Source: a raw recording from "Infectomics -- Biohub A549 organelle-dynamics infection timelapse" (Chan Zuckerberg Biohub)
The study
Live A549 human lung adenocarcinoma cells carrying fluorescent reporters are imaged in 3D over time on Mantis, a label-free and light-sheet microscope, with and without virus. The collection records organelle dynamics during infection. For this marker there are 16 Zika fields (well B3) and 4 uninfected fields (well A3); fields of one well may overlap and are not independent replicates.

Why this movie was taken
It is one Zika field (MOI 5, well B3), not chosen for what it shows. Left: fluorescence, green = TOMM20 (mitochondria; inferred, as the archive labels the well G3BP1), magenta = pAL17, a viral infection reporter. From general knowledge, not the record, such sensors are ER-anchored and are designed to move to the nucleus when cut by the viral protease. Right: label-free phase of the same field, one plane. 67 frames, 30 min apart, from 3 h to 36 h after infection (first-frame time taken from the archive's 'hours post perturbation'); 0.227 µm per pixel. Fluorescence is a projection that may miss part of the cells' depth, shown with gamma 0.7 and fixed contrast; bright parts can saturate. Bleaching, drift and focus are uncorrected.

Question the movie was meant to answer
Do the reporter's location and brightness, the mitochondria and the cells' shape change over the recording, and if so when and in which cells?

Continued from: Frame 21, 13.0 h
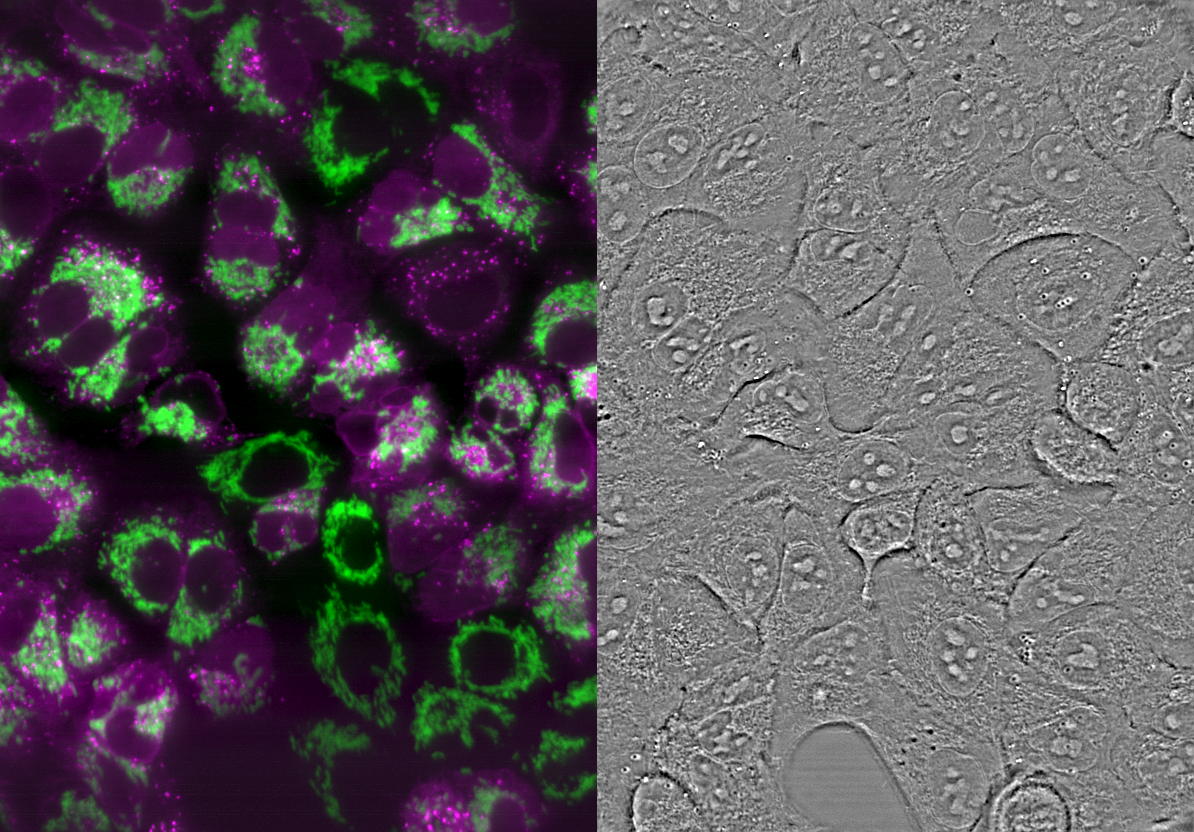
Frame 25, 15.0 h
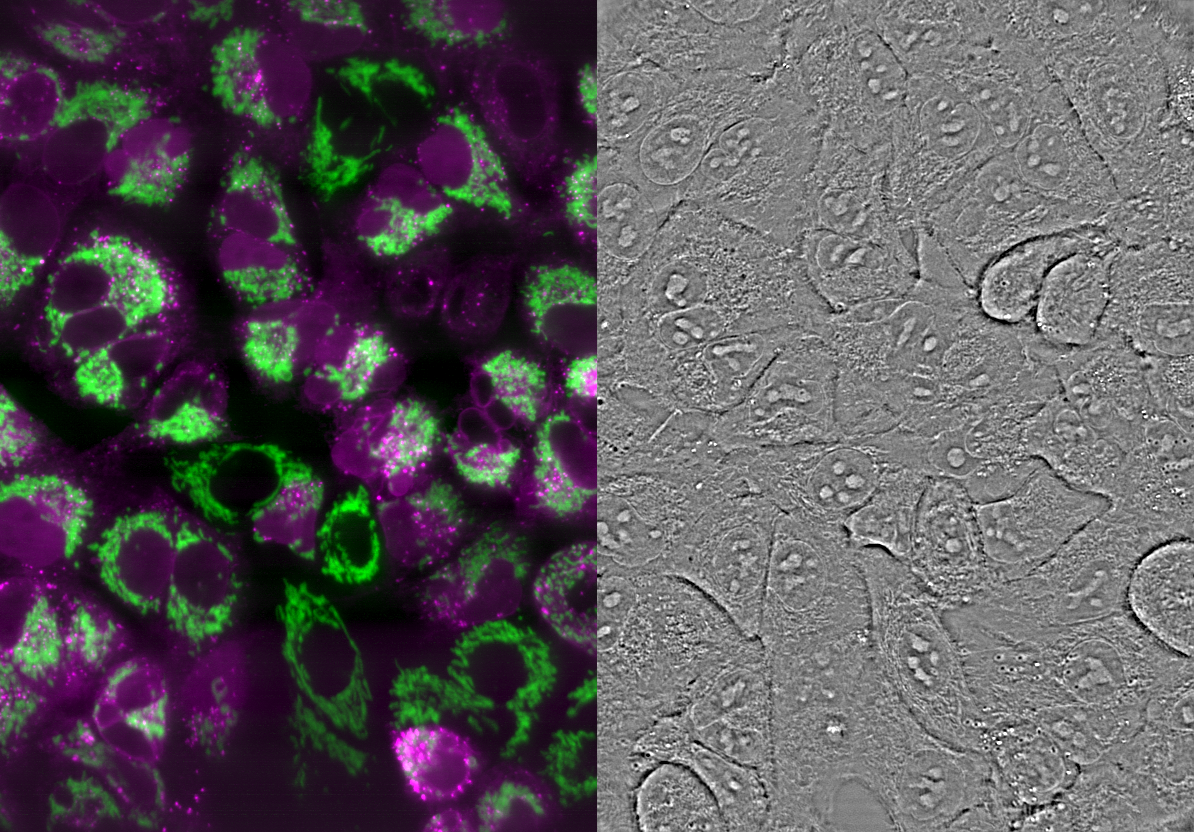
The first gradual nuclear gain of pAL17 outside mitosis is now appearing, while division continues. In the lower daughter of the upper-left division, the nucleus closed by 10.0 h at about cytoplasmic brightness; between 13 and 15 h it brightened by about a third and now outshines its cytoplasm. Envelope re-formation was hours earlier, so post-mitotic re-import explains this poorly. Early cleavage of the ER-held reporter would fit; one cell is not proof.

A cell with pAL17 but almost no TOMM20 signal, in the right-centre, lost its nuclear boundary as it rounded to a teardrop by 14.0 h. It was a sphere with puncta drawn inward at 14.5 h and two daughters with re-forming nuclear rims by 15.0 h. The bright lower-edge cell was indeed dividing: it gave two small bodies by 13.5 h, one blebbed, and by 15.0 h that daughter had spread, with pAL17 strongest in its cytoplasmic puncta and nuclear rim rather than inside the nucleus. A right-edge cell is now round, with mitochondria scattered around an emptier centre, probably in mitosis.

The fifth mother's daughters show several separate pAL17-edged nuclear lobes, perhaps from imperfect chromosome segregation. The compact sister has pulled in its tail and flattened, and spreading neighbours have almost closed the large gap.

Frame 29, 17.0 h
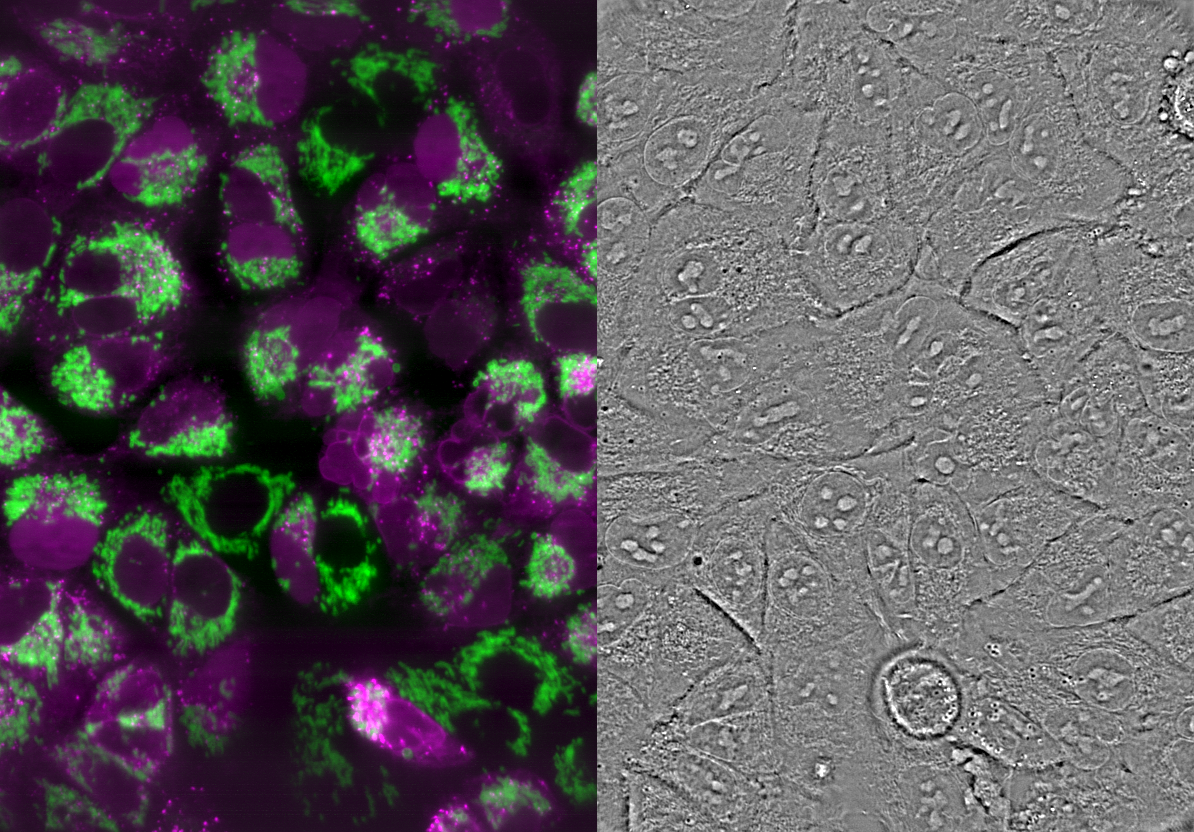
PAL17 is now building up in several interphase nuclei, the change expected if viral protease is releasing it from the ER. The upper-left nucleus that led this rise has gone from about 1.3 to 2 times its surroundings since 15.0 h; an upper-right nucleus and one at the top centre are brightening too, and one at the left edge is a filled disc with dark nucleoli. None of these cells rounded in this interval, so re-import after mitosis does not explain it. Less overlap from mitochondria may add a little, and cleavage itself is inferred.

Division continues. The right-edge cell was indeed mitotic: it had pinched and blebbed by 15.5 h, and compact daughters with mitochondria around re-forming nuclei followed. The TOMM20-poor daughters flattened, exchanging bright rims and puncta for faint nuclear haze, consistent with post-mitotic re-import.

The elongated reporter-poor cell in the lower sheet pulled in by 16.5 h and was a phase-bright sphere by 17.0 h. Its mitochondria faded, perhaps because the rounded cell rose above the imaged depth. Mitotic entry is plausible, but detachment or early death is not excluded. The bright pAL17 daughter elongated and moved toward it. The compact reporter-poor cell has spread, opening its mitochondrial ring into two crescents, and the multilobed nuclei persist.

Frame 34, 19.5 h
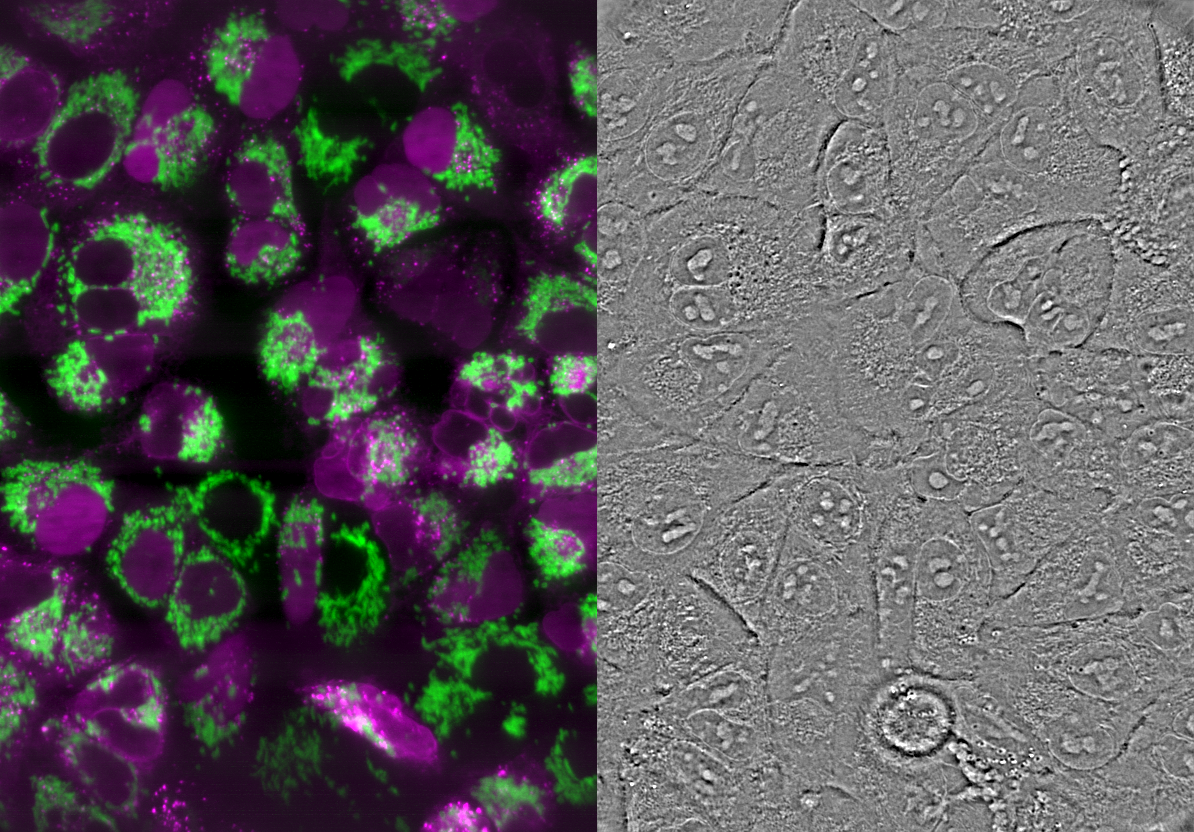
Nuclear filling with pAL17 is continuing in cells that are not dividing. Since 17.0 h the upper-left, upper-right and top-centre nuclei have each gained roughly a third or more, smoothly and with nucleoli left dark, and the left-edge nucleus remains filled. Sustained gains in several cells favour release from the ER over chance overlap; in dengue-infected cells an NLS-tagged ER reporter likewise builds up in nuclei over hours as it is cut (PMC12336820). Other nuclei remain dark, including the abutting pair on the left, so timing or infection differs between cells.

The rounded reporter-poor cell in the lower sheet has probably stalled or is dying. It has stayed a phase-bright sphere since 17.0 h without a midline band or daughters, whereas the divisions followed here took about 1-1.5 h once a cell had rounded. Mitotic arrest, detachment or death would all fit, making the ordinary mitosis I suggested less likely. Zika cannot be named as the cause.

The multilobed daughters persist, with more mitochondria-free, pAL17-rimmed compartments separating their mitochondria into clumps; these are probably nuclear lobes, though dilated ER could look similar. The TOMM20-poor daughters have drawn together into a shared, sharply bordered dome, probably by contraction. Many mitochondrial networks stay intact.

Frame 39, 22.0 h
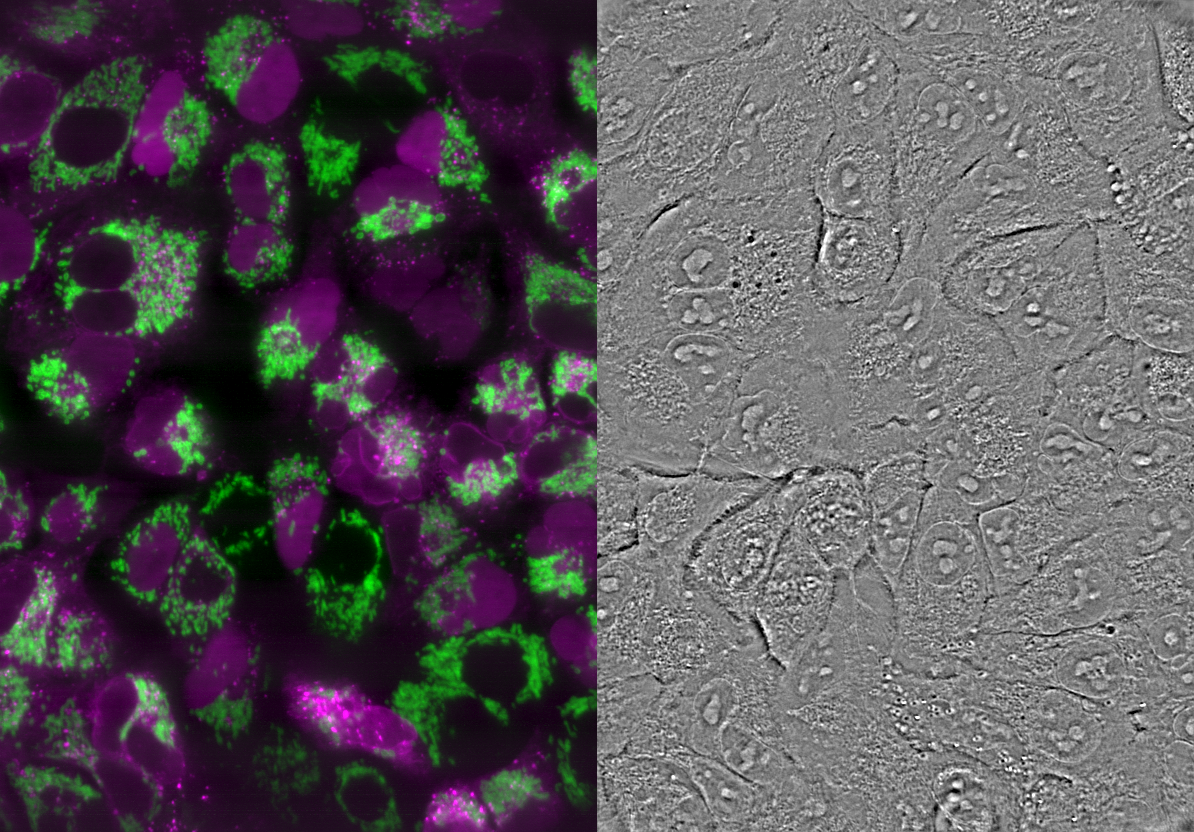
PAL17 filling is spreading to more interphase nuclei, and one filled cell has divided. The upper-right nucleus has kept its gain, as have the upper-left and top-centre nuclei. The two sisters of the crescent cell, whose nuclei stayed dark after their 10.5 h division, are now brightening about 11 h later. That delay argues against re-import and favours gradual release from the ER. The abutting pair on the left still has dark, rimmed nuclei.

The high-reporter cell at the left edge had a filled nucleus for hours before it entered mitosis. Its nucleoli were gone by 20.5 h, and at 21.0 h the boundary was lost, with reporter and mitochondria scattered. The cell had pulled back and thickened by 21.5 h; by 22.0 h two bodies with separate reporter signals lay there, probably daughters. High nuclear reporter therefore did not prevent division.

The rounded reporter-poor cell became irregular and blebbed by 20.5 h, then shifted downward. A TOMM20 ring now matches its likely position in phase, so it may have survived and resettled, though its identity is uncertain. The three clustered left-centre cells have contracted, leaving retraction fibres. Their mitochondria look more granular, and the uppermost ring has broken up and dimmed, from stress, early mitosis or lifting out of depth. The domed daughters have partly relaxed.

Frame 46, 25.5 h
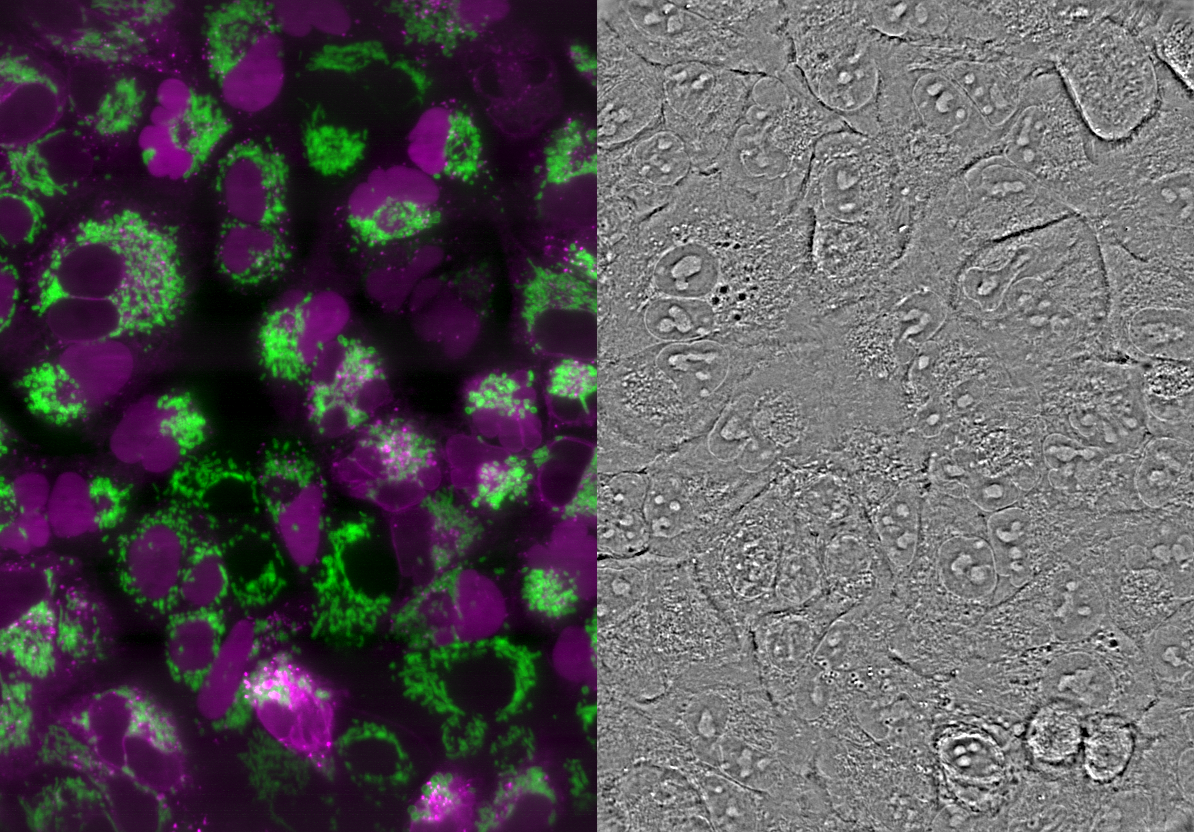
Division and nuclear reporter gain are now running side by side. The crescent cell's two sister nuclei, interphase since about 11 h, have filled with pAL17, one brightening by well over half since 22.0 h; with no new mitosis, gradual release from the ER is the better explanation. Several filled nuclei, notably the upper-left one, have become deeply lobed beside compact mitochondria. In other Zika-infected A549 cells, replication vesicles cluster at the MTOC on one side of the nucleus (PMC13288479); such a mass could press on it, but contraction could do this as well.

In the left-centre cluster, the contraction I attributed partly to stress was largely mitotic rounding. The lower-right member gave two bodies by 23.0 h, and by 24.0 h both had re-formed nuclei with pAL17 haze inside mitochondrial rings. The uppermost reporter-poor cell probably divided too, leaving two flat daughters with empty nuclei. The left-edge high-reporter cell's division is confirmed by paired, pAL17-filled nuclei by 24.0 h. A large upper-left cell rounded by 23.0 h and was probably replaced by two daughters. In the lower sheet, a TOMM20-dim sphere became two small bodies at 25.5 h, while a reporter-poor upper-right cell is now rounding.

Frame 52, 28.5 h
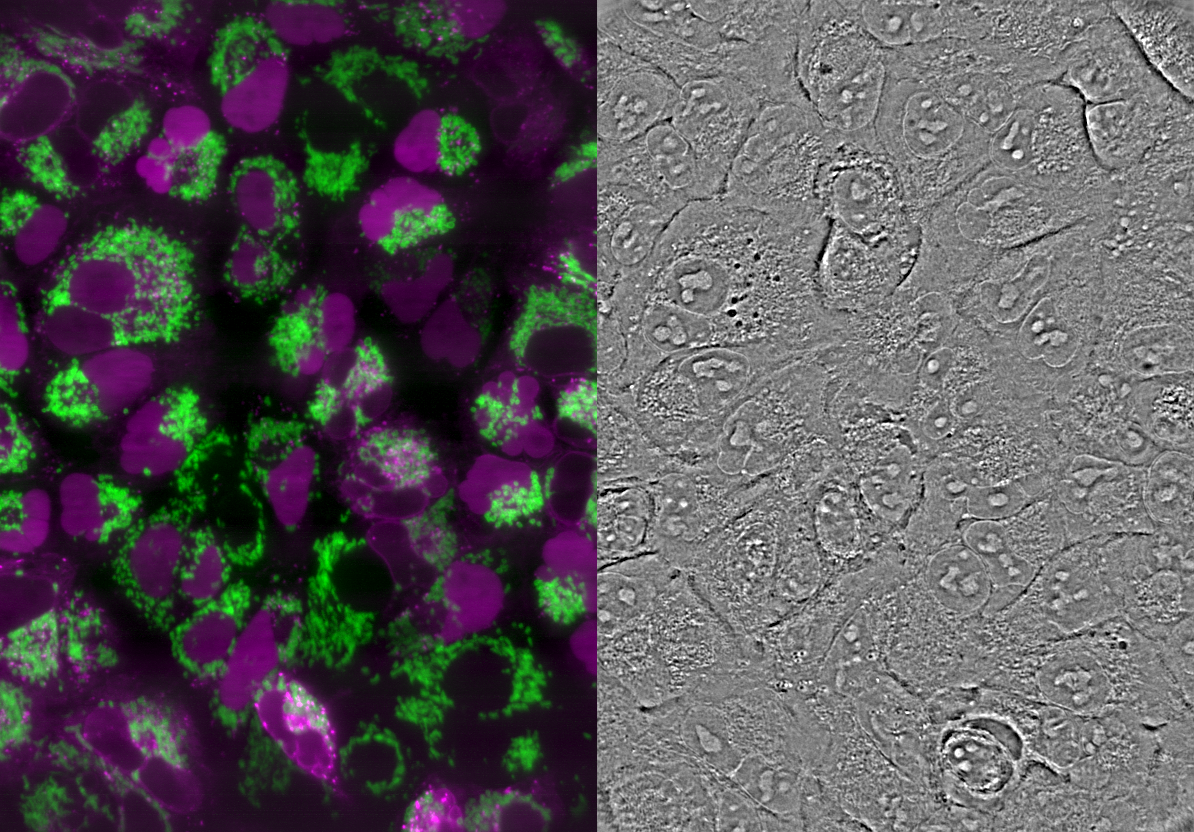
Nuclear pAL17 gain has now reached cells that had stayed dark until this interval. On the left, the two abutting nuclei inside the large mitochondrial mass were dark with bright rims; since about 25 h the upper one has roughly doubled and the lower one is following, without any mitosis. They came from two cells that drew together, and the lag suggests they remain separate, though fusion is not excluded.

Two neighbouring cells in the right-centre show the same switch. Their filling had begun by 25.5 h; by 28.5 h their pAL17 puncta had largely faded while all lobes of the adjoining nuclei filled evenly, as nuclear lobes would and dilated ER would not. Neither cell rounded. Gradual cleavage from the ER fits all these cells, though it is not measured directly. A mitochondria-rich cell at the right edge keeps a dark nucleus, so the response is uneven.

Division continues: the reporter-poor upper-right cell was a sphere at 26.0 h, two daughters by 26.5 h, and flattening by 28.5 h. The lower TOMM20-dim daughters resettled by 27.0 h. The stacked upper-centre cells contracted around bounded nuclei at 28.5 h, probably by cortical contraction. The reporter-poor domed cell in the lower sheet keeps its nucleus and mitochondrial ring, weakening my suggestion that it was dying.

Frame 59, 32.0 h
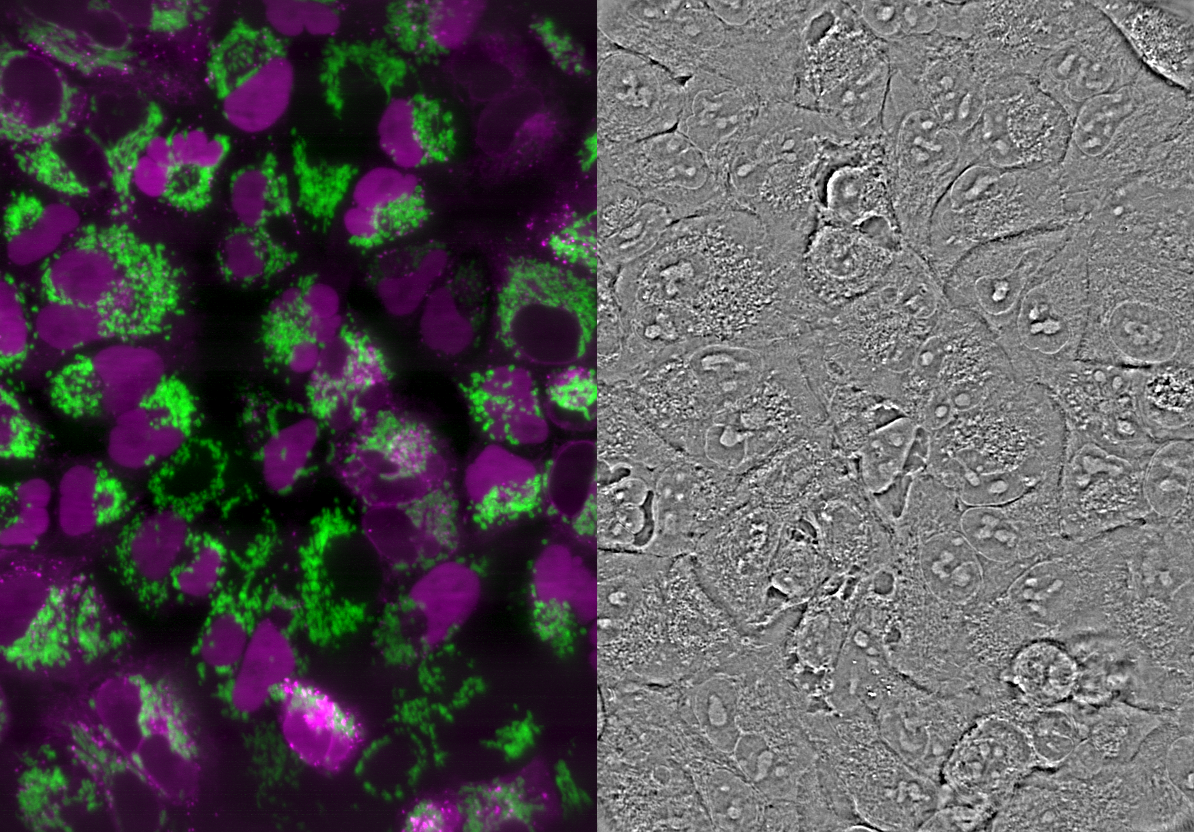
Nuclear pAL17 is now high in most reporter-expressing cells. The abutting left nuclei, dark until about 25 h, have risen further since 28.5 h and both are now filled, with rims no longer standing out. Both right-centre cells keep pAL17-filled nuclei, so the enrichment lasts, as expected for reporter released from the ER. A neighbour still holds puncta among its mitochondria beside faint nuclei, and the right-edge cell's nucleus stays dark, so some cells are late, uninfected or unresponsive. The upper-left nucleus curves further around its mitochondria with little further pAL17 gain, consistent with juxtanuclear organelles or a viral compartment pressing on it.

Cells are still able to divide. The reporter-poor cell with the wide mitochondrial arc, in the lower right, was a phase-bright sphere by 31.0 h with dim, scattered mitochondria. By 32.0 h two bodies lie there, probably daughters. Its domed neighbour has broadened and opened its mitochondrial ring, so it has survived.

The stacked upper-centre cells stayed contracted around bounded nuclei, which suggests more than a brief blebbing episode. A left-edge cell and a spindle-shaped central cell also opened clefts at their margins. Weakened adhesion or raised cortical tension would fit, and infection may contribute, but crowding could do the same.

